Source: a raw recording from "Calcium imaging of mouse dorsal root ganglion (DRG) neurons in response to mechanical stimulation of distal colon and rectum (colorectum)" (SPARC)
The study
The authors image ganglia from T12 to S1, still connected to the colorectum in warm Krebs solution, to map where colorectal sensory neurons lie and test their responses to mechanical and chemical stimuli. This dataset is part of a larger study of nociceptive neurons serving the distal colon and rectum.

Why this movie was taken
It is one of many routine recordings across ganglia, mice and stimuli, and was not chosen for what it shows. It films the T12 ganglion of mouse 20200827 (zymosan group; the record does not explain the treatment), live, ex vivo and in widefield. VGLUT2 sensory neurons express GCaMP6f, brighter when calcium rises; few of a ganglion's neurons serve the colon. The stimulus, read from the file name, is probably graded distension, 15 to 60 mmHg; onset times are not recorded. Left: fluorescence as deposited, reduced in size. Right: the same field aligned, showing each spot's rise over baseline relative to its surroundings (black none, white 6%), lightly smoothed. The right panel hides field-wide changes; focus shifts, movement, debris or dust can light it up. One frame in 7 of 1225 was kept (175), so brief events can be missed. Scale and frame times are unknown; complete recordings in this series last about 30 to 35 s.

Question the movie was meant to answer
Does calcium change in any neurons of this ganglion during the recording, and if so where, when and for how long?

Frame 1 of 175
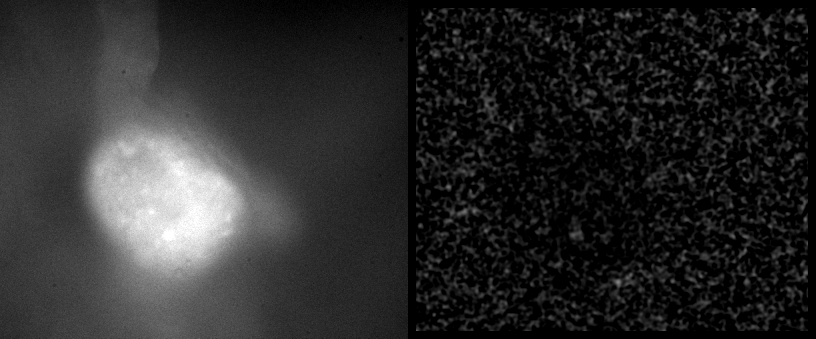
The T12 dorsal root ganglion is at or near rest, its sensory neurons holding calcium low while they wait for input from the gut. Each neuron's soma sits on a branched axon, one branch reaching peripheral tissue and the other the spinal cord; the nerve trunk leaving one end of the ganglion and the fainter taper at its side are probably the nerve and root. When distension stretches the colorectum, mechanosensitive endings depolarise and send action potentials inward. In sensory neurons generally, spikes that invade the soma open voltage-gated calcium channels; GCaMP6f then brightens quickly, and in colorectal ganglia of the same kind of mouse it usually returns to baseline within one to two seconds (PMC6513768). The experiment asks which few somata, among many serving skin, muscle and other viscera, do this.

The ganglion already glows, with somata of uneven brightness; this reflects resting GCaMP6f, differing expression and overlapping out-of-focus cells, so a bright soma is not necessarily an active one. The rise over baseline is mostly noise, inside and outside the ganglion. One faint, soma-sized patch coincides with a bright neuron near the ganglion's edge, opposite the nerve trunk. It could be slightly raised calcium, perhaps spontaneous firing, but a small focus shift or fluorescence not yet bleached could look the same, and one frame cannot decide.

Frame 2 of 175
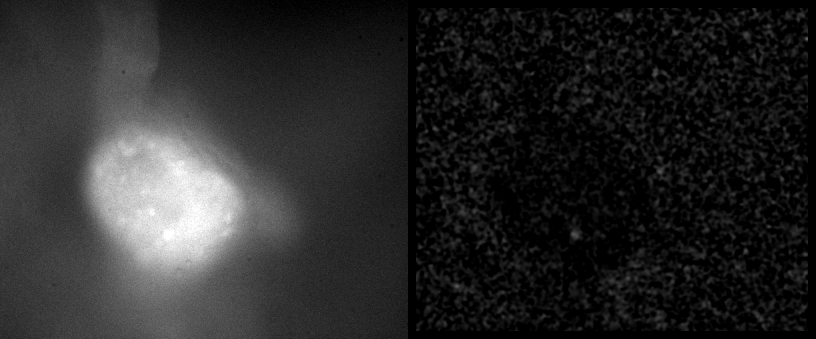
Nearly all of the ganglion's neurons stay at rest, with no sign yet of a volley arriving from the colorectum. The one candidate is the bright neuron on the side away from the nerve trunk. Its faint rise is still there, now more compact and clearer against a quieter background, while the neurons around it show nothing above noise. Repetition at the same soma makes random noise a weaker explanation than it was in the first frame.

If this recording has the usual length, the interval is roughly a fifth of a second, shorter than GCaMP6f typically takes to clear from a soma. The neuron could therefore be firing at a low rate, or its calcium could be decaying after spikes that preceded the recording. A slight focus change would also show most strongly at such a bright, sharp-edged cell, so activity remains only possible. A clear fall and a second rise in this soma alone would favour firing.

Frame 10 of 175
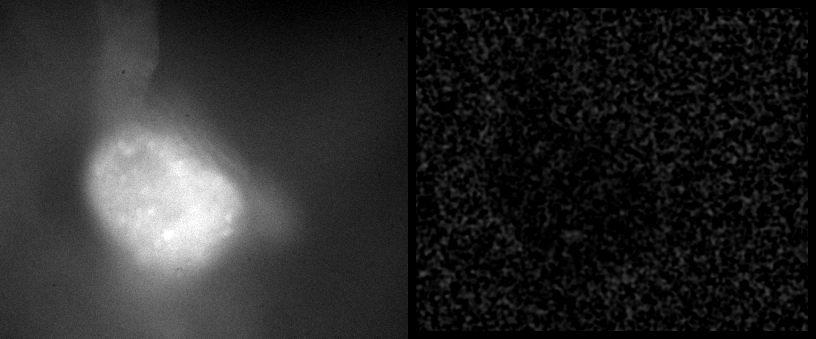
The ganglion stays quiet, and the bright neuron away from the nerve trunk loses only part of its small excess signal. The excess falls by roughly 40 to 45% over about a second and a half, if the recording has the usual length, yet at the end it still stands above anything seen at other somata. No other soma rises, so there is no evidence of a volley from the colorectum.

Near the end of the interval the whole ganglion shifts slightly toward the nerve trunk, by a few hundredths of a soma's width, and stays there. This could be a tug on the nerve as the colorectum is filled, though nothing in the recording reports pressure.

A partial fall without a new rise weakens the idea of continued firing. Calcium being cleared after earlier spikes remains possible, but the whole ganglion is also dimming, fastest at the start, so bleaching of this very bright cell could produce the same decline, as could the small shift. Because the onset was never seen, this remains only a possible calcium transient.

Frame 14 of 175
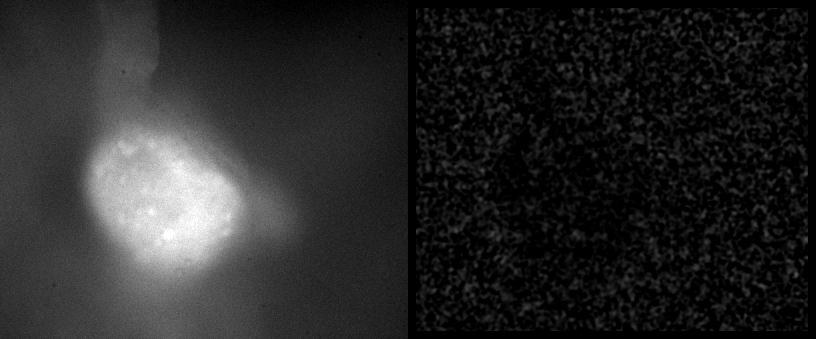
The ganglion stays at rest, with no soma gaining calcium beyond the flicker seen equally in cell-free areas. The bright neuron away from the nerve trunk has stopped fading: its faint excess holds steady, at a little over half its starting strength, with no second rise.

A level that stays flat for most of a second, if the recording has the usual length, does not look like GCaMP6f clearing after a burst, which should go on falling toward baseline. It fits better with a bright cell that is bleaching slowly or sits slightly differently relative to focus, and firing remains unproven. The ganglion also keeps its slightly shifted position. If that shift marks the start of distension, the afferents it recruits at this level are too few, too deep or too weakly driven to detect here. Isolated brief transients could still fall between the kept frames.

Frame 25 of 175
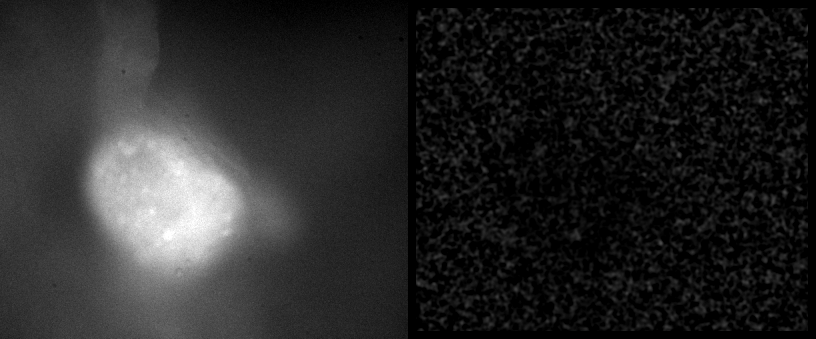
The ganglion remains at rest for roughly two more seconds, if the recording has the usual length, and no new soma gains calcium. The bright neuron away from the nerve trunk keeps the same faint excess throughout, neither rising nor falling. The flicker is weaker over the bright ganglion than over the dim surroundings, so a faint patch there is easier to notice.

A plateau this long, with no onset and no decay, fits poorly with GCaMP6f clearing after a burst. Steady low-rate firing could sustain it in principle, but bleaching is simpler: the whole ganglion has lost about 2% of its glow since the start, and a very bright soma that loses slightly more than its neighbours would show a lasting early excess. No other neuron rises with it, so nothing here indicates a volley from the colorectum.

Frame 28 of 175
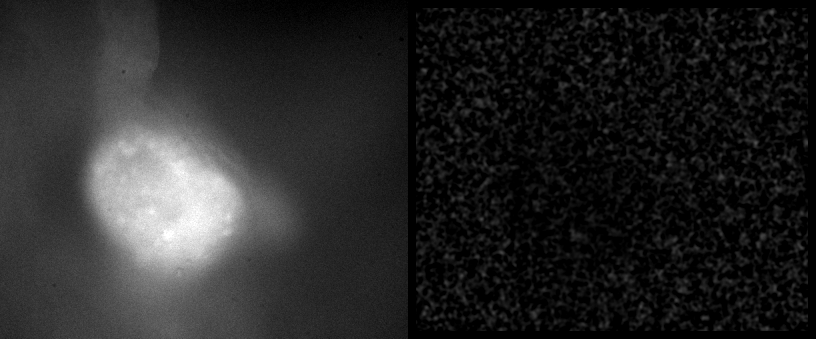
The ganglion stays quiet over this short interval, roughly half a second if the recording has the usual length, and no sensory neuron shows a new calcium rise. Flicker in the cell-free surroundings is at least as strong as anything over the other somata. The bright neuron away from the nerve trunk keeps its faint, steady excess with no new onset, so it adds no support for firing.

A volley strong enough to load several somata with calcium would probably outlast the gap between kept frames, so its absence suggests that no such volley reached this ganglion. The ganglion still holds the small displacement toward the nerve trunk. If distension is what pulls it, that pressure recruits few or no imaged T12 neurons; if not, the stimulus may not have begun. Single spikes remain possible, since their small, brief GCaMP6f signals could be lost in the noise or fall between kept frames.

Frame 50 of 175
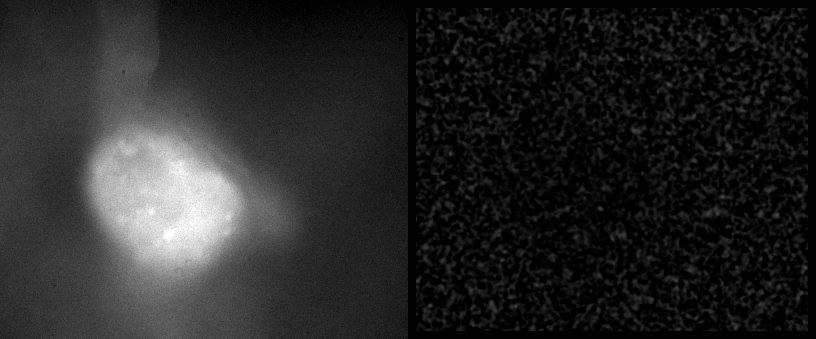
One sensory neuron probably makes a brief calcium rise late in this interval, about four seconds long if the recording has the usual length, while the rest of the ganglion stays at rest. The soma lies near the ganglion's margin, on the flank nearer the side taper. Its signal climbs to about 2% above its surroundings, stays high for roughly four kept frames and then drops, so the main rise lasts a little under a second; a weaker flicker follows at the same place. A few spikes read by GCaMP6f would look like this, and the rise exceeds anything seen at other ganglion sites.

The ganglion springs back from its displaced position early in the interval, after about five seconds, and is pulled toward the nerve trunk again about a second and a half later. In similar preparations, distension is given as five-second steps (PMC6513768), so these shifts probably mark the end of one step and the start of a second. The marginal neuron's rise begins roughly half a second after the second shift, when the tissue is again still, so movement is a poor explanation. A response to stretch is possible, but one event cannot separate it from spontaneous firing.

The bright neuron's excess drops as the tissue moves for the second time, as bleaching combined with a small focus change would predict.

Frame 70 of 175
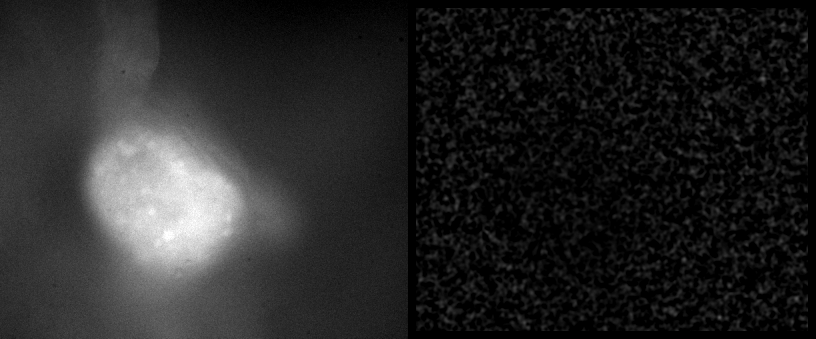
The ganglion stays at rest for nearly four more seconds, if the recording has the usual length, and no sensory neuron shows a clear calcium rise. The marginal neuron on the side-taper flank gives at most a weak flicker lasting about three kept frames, just as the ganglion springs back from its displaced position. It is too small to call firing, and the movement at that moment makes it harder to trust. The bright neuron away from the nerve trunk keeps only a weak, steady excess with no new onset.

The ganglion has again been held toward the nerve trunk for about five seconds, so this was probably a second distension step. In other recordings from colorectal afferents, many stretch-sensitive fibres keep firing while distension is held, which should keep somatic GCaMP6f raised for seconds, too long to miss between kept frames. Its absence suggests that such neurons are few or absent here, lie deeper than the focal plane, or were driven too weakly. The overall glow only continues its slow fall, as bleaching would produce, so there is no sign of widespread activation.

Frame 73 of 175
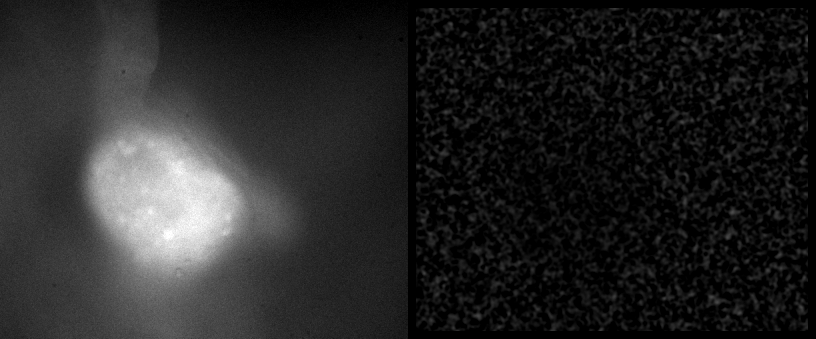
The ganglion's neurons stay at rest over this short interval, roughly half a second if the recording has the usual length, although the tissue itself moves. At the end the ganglion is pulled toward the nerve trunk for a third time, farther than before, which probably marks the start of a third and stronger distension step. No soma brightens with it, and the strongest flicker lies in the cell-free surroundings beyond the ganglion, where there are no somata to fire. Neither the marginal neuron nor the bright neuron away from the nerve trunk gains calcium.

GCaMP6f rises within tens of milliseconds, but the pull comes only in the last kept frame, so this interval cannot show how the neurons respond to it. Before the pull, the quiet shows no lingering activity from the previous step. One or two spikes in a deep or dim neuron could still be missed, since their small signal would be diluted by out-of-focus glow from neighbours.

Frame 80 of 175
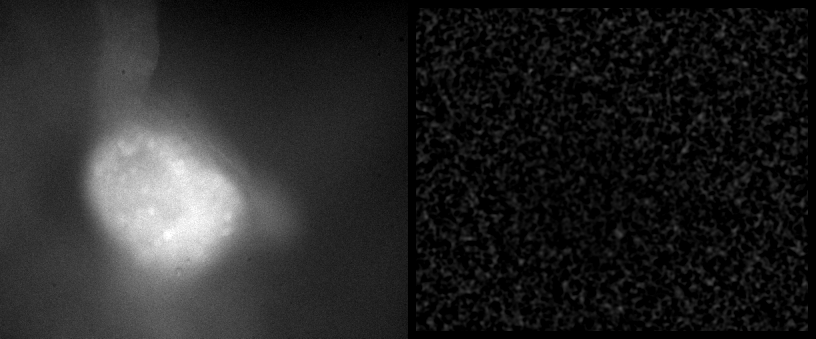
The marginal neuron on the side-taper flank probably begins to load calcium again at the end of this interval, a little over a second long if the recording has the usual length. In the last two kept frames a compact excess climbs at its soma, just inside a small group of bright somata at the ganglion's edge, and ends above the flicker of other ganglion sites. It lies at the same soma as this neuron's earlier rise, which makes chance a weaker explanation.

The ganglion meanwhile holds the position to which it was just pulled, so the probable third distension step is under way. The rise starts about a second after that pull, while the tissue is nearly still, so movement does not explain it. A sensory neuron driven by stretch could fire with such a delay, but so could a spontaneously active one.

The bright neuron away from the nerve trunk shows no new rise, and no group of somata brightens together, so there is no sign of a volley from the colorectum.

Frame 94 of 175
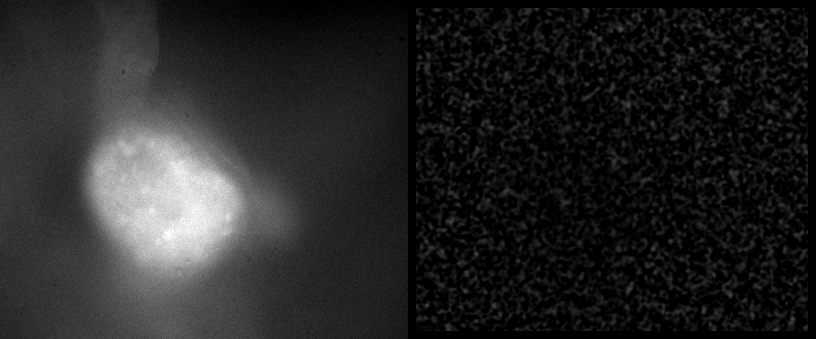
The marginal neuron on the side-taper flank completes a small, brief calcium rise, while the rest of the ganglion stays at rest. Its signal holds near 2% above its surroundings for about two kept frames, is falling by the third and has sunk into the flicker within roughly half a second, if the recording has the usual length. It does not return in the remaining two seconds or so.

A rise and loss within about a second fits one or a few action potentials opening somatic calcium channels, with GCaMP6f dimming as calcium is cleared. This is very probably the same neuron that rose earlier, because the two signals overlap on one soma. A focus shift should also have altered the neighbouring bright somata, and drifting debris would hardly return to the same cell.

The ganglion stays displaced throughout, so the probable distension step is still being held. The neuron's signal never becomes sustained and does not spread to others, so a brief response to stretch and spontaneous firing both remain possible.

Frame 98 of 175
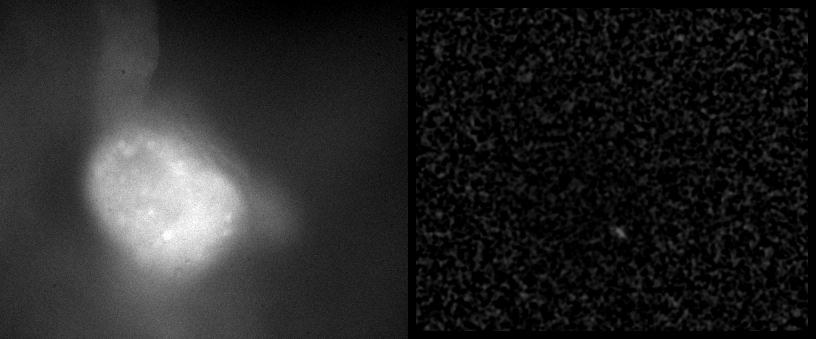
The marginal neuron on the side-taper flank very probably loads calcium for a third time, and its signal is still climbing when the interval ends. Its soma is indistinguishable from noise at first, then shows a faint excess that strengthens over the last three kept frames, about half a second if the recording has the usual length. It now stands clearly above all other flicker, at about 2% over its surroundings.

GCaMP6f reports a single spike within tens of milliseconds, so a climb this slow would fit a short train of action potentials, each adding calcium before the last is cleared, although noise and smoothing could make one sharp rise look gradual. The small size probably reflects dilution by glow from neighbouring cells. The soma is the same as in the two earlier rises, which makes all three more credible as firing.

The ganglion springs back from its displaced position in the last two kept frames, so the probable third distension step ends here. The neuron's rise appears to begin a frame or two before the spring-back, so release of stretch does not neatly explain it. No other soma joins it.

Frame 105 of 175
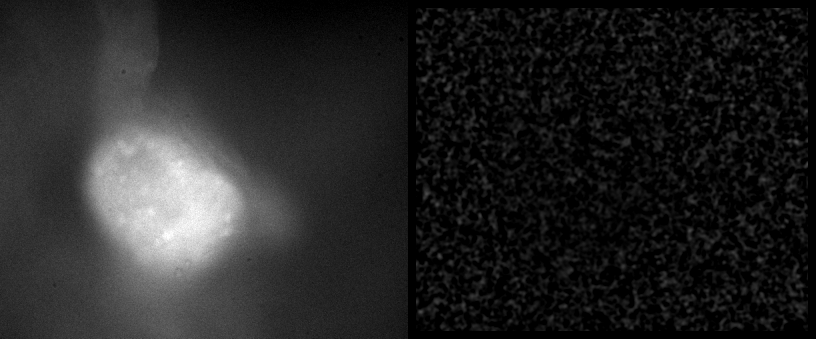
The active neuron at the ganglion's margin, on the side-taper flank, stops loading calcium and clears it, so its transient ends here. Its signal stays near its peak for one or two kept frames, is still clear in the third and sinks into the flicker in the fourth or fifth. The fall takes a little under a second if the recording has the usual length, and the whole event a little over one, matching the one to two seconds that GCaMP6f takes to recover in colorectal ganglia (PMC6513768).

A smooth rise and fade fixed at one soma fit one or a few spikes, after which pumps and buffers lower calcium and GCaMP6f releases it. The ganglion remains in its released position until the very end of the interval, well after the signal has gone, so displacement did not create it. Firing is now the best reading.

No other soma brightens. Three brief events in the same cell, at uneven intervals and without a sustained plateau, suggest intermittent firing, spontaneous or weakly driven, rather than a response held throughout a distension step.

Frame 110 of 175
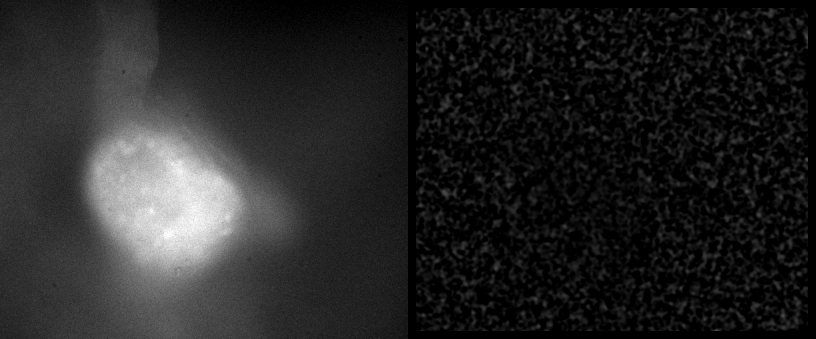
The ganglion's neurons are at rest and stay there for just under a second, if the recording has the usual length, although the tissue is pulled toward the nerve trunk for a fourth time at the start. The pull is the largest so far and probably marks the start of a fourth distension step. The marginal neuron on the side-taper flank has cleared its calcium and makes no new rise, no other soma gains calcium above the flicker, and the neuron away from the nerve trunk stays quiet.

Two pinpoint excesses recur, one on the nerve trunk and one just outside the ganglion, but both coincide with fixed dark specks and are much smaller than a soma. They are dust on the optics against which the tissue has just moved, not axons or neurons firing.

The marginal neuron's silence at what should be the strongest pull so far argues against a simple response to the onset of stretch, though a delayed response could still follow.

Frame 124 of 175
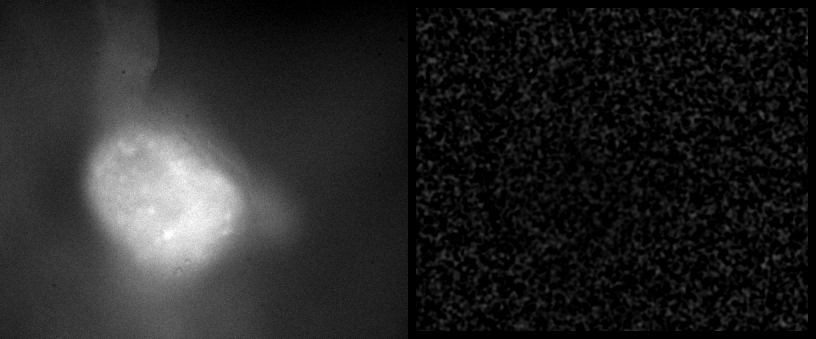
The ganglion stays at rest for roughly two and a half seconds more, if the recording has the usual length. No sensory neuron gains calcium: flicker over the somata is no stronger than in the cell-free surroundings, and no soma-sized excess persists. The marginal neuron on the side-taper flank remains at baseline, as does the bright neuron away from the nerve trunk.

The ganglion is held toward the nerve trunk all this time, so the probable fourth distension step, by its order the highest pressure, is under way. In lower ganglia, muscular colorectal afferents with a low threshold respond at every pressure and high-threshold ones at 30 mmHg and above (PMC6513768). The marginal neuron rose during the second and third displacements but is silent so far in the fourth, so it fits neither class well. Spontaneous firing at uneven intervals, about seven and then three seconds apart, is now somewhat more likely. A sustained, strong response in the imaged neurons should have kept GCaMP6f raised across several kept frames, so none is evident. Small, short spike trains could still be missed.

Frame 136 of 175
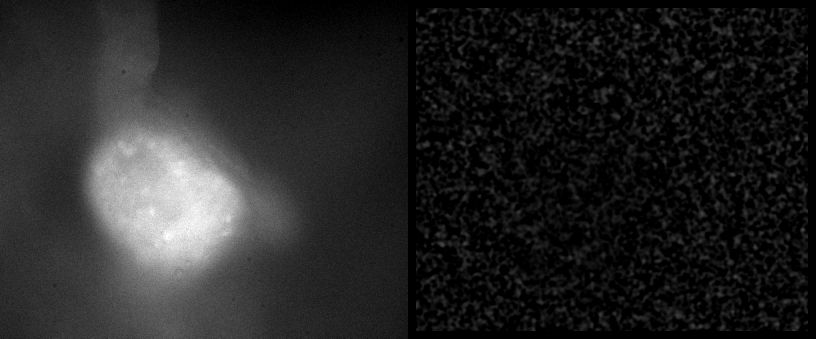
The ganglion's neurons stay at rest for a little over two more seconds, if the recording has the usual length, while the tissue springs back near the middle of the interval. This is the largest movement of the recording and probably marks the end of the fourth distension step. No sensory neuron gains calcium with it. The strongest flicker lies in the cell-free surroundings and moves from place to place, whereas a loaded soma would stay bright at one site across kept frames. The marginal neuron on the side-taper flank and the bright neuron away from the nerve trunk both remain at baseline.

The marginal neuron has now been quiet for over six seconds since its third probable firing event, through the whole of what was probably the strongest stretch and its release. A slowly adapting afferent would be expected to fire while distension is held, and a rapidly adapting one when it starts or stops. Its earlier events therefore look more like spontaneous firing, although fatigue of a stretch-sensitive ending or spikes missed between kept frames cannot be excluded.

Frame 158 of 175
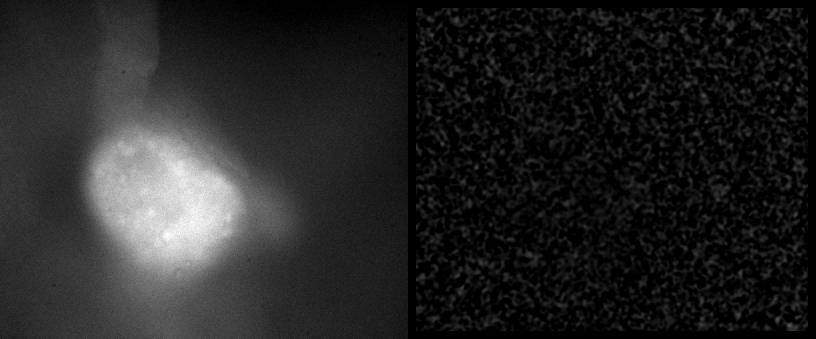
The ganglion stays at rest for about four more seconds, if the recording has the usual length, and no sensory neuron visibly gains calcium. The marginal neuron on the side-taper flank and the bright neuron away from the nerve trunk both remain at baseline. The faintest patches over the field do not persist at any soma. The one slightly denser patch at the end lies beyond the side taper, where no soma is visible, so it is most likely noise.

The ganglion no longer makes the abrupt shifts that came in a regular cycle before, so the series of distension steps is probably over and this looks like a period after the stimulus. The marginal neuron has been silent for about ten seconds since its third probable firing event, and no cell shows a discharge that outlasts the steps. Because the signal is measured against local surroundings, a slow, ganglion-wide change in calcium would not register there; the overall glow shows only the slow fall expected from bleaching.

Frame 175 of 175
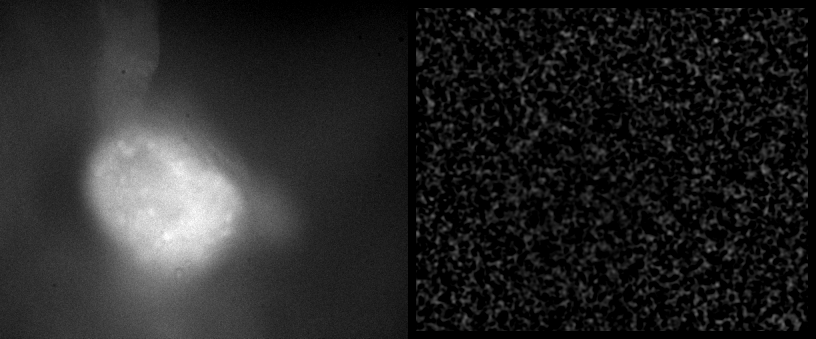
The ganglion ends the recording at rest: over the last three seconds or so, if the recording has the usual length, no sensory neuron gains calcium. The flicker strengthens in the final frame, but across the whole field and most clearly where there are no cells, so it is noise, probably from less temporal smoothing at the end of the recording, not a late volley.

Over the whole movie, only the marginal neuron on the side-taper flank probably fired, in three transients of about a second each, peaking roughly 8 to 9, 14 to 16 and 17 to 20 s in, followed by about 13 s of silence. The early excess of the bright neuron away from the nerve trunk faded over many seconds and is best explained by bleaching, helped by small movements. Four regular displacements of the ganglion probably mark the distension steps; the neuron was silent in the first and fourth, so it cannot be assigned to the colorectum. No neuron held raised calcium as a slowly adapting afferent under held distension would be expected to, and small or deep responses could have been missed.

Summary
Dorsal root ganglion neurons carry signals from the gut and other tissues to the spinal cord. When spikes invade a soma, they open its calcium channels; GCaMP6f brightens, then dims as pumps and buffers clear the calcium. Times assume the usual recording length. The T12 ganglion was almost silent for the whole 30 to 35 s. One neuron near its margin, on the side-taper flank, probably fired three times. Each rise reached about 2% over its surroundings, lasted about a second and sat on the same soma; the peaks came at roughly 8 to 9, 14 to 16 and 17 to 20 s. It then stayed at rest for about 13 s, and no other soma joined it. The bright neuron away from the nerve trunk began with a faint excess that declined over most of the first 20 s, partly when the tissue moved, which bleaching and small movements explain better than firing. The whole ganglion also shifted slightly toward the nerve trunk four times, for about five seconds each and a little farther each time, probably as the distension steps tugged on the nerve.

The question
Yes, probably in one neuron, near the margin on the side-taper flank, just inside a small group of bright somata. Its transients span about frames 42 to 47, 79 to 84 and 95 to 102. Frame 50 falls just after the first, frame 80 catches the rise of the second and frame 98 the peak of the third. A weak flicker at the same soma near frame 66 is undecided. Pressure was not recorded, but the ganglion was displaced over about frames 8 to 31, 40 to 64, 73 to 97 and 106 to 129, a timing that repeats in another recording of the same ganglion and matches the five-second steps used in similar work (PMC6513768). If these are the steps, the first two transients fell within the second and third, the third straddled the end of the third, and none came in the first or fourth. No sustained or grouped response appeared; brief, deep or ganglion-wide changes could be missed.

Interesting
First, the marginal neuron fired at uneven intervals, about 7 and then 3 s, and was silent during the probable strongest step. I am fairly confident that it fired, but not of the cause; spontaneous firing is somewhat more likely than a stretch response. Repeated distensions with a pressure trace, undistended controls and retrograde colorectal labelling would test this; blocking conduction in the peripheral nerve would show whether the spikes arise outside the ganglion.

Second, the ganglion's own movement may serve as a stimulus clock. It grew from step to step, as rising pressure would predict, but the link is inferred. Recording pressure together with tissue position, and repeating the steps with the nerve slackened, would test it.

Third, strikingly bright somata mostly stayed inactive, and the firing neuron was not one of them. Their brightness may reflect more GCaMP6f, higher resting calcium or a shallower position; I cannot rank these. Calibrating minimum and maximum fluorescence would help, and high potassium at the end would show whether the silent neurons can still respond.

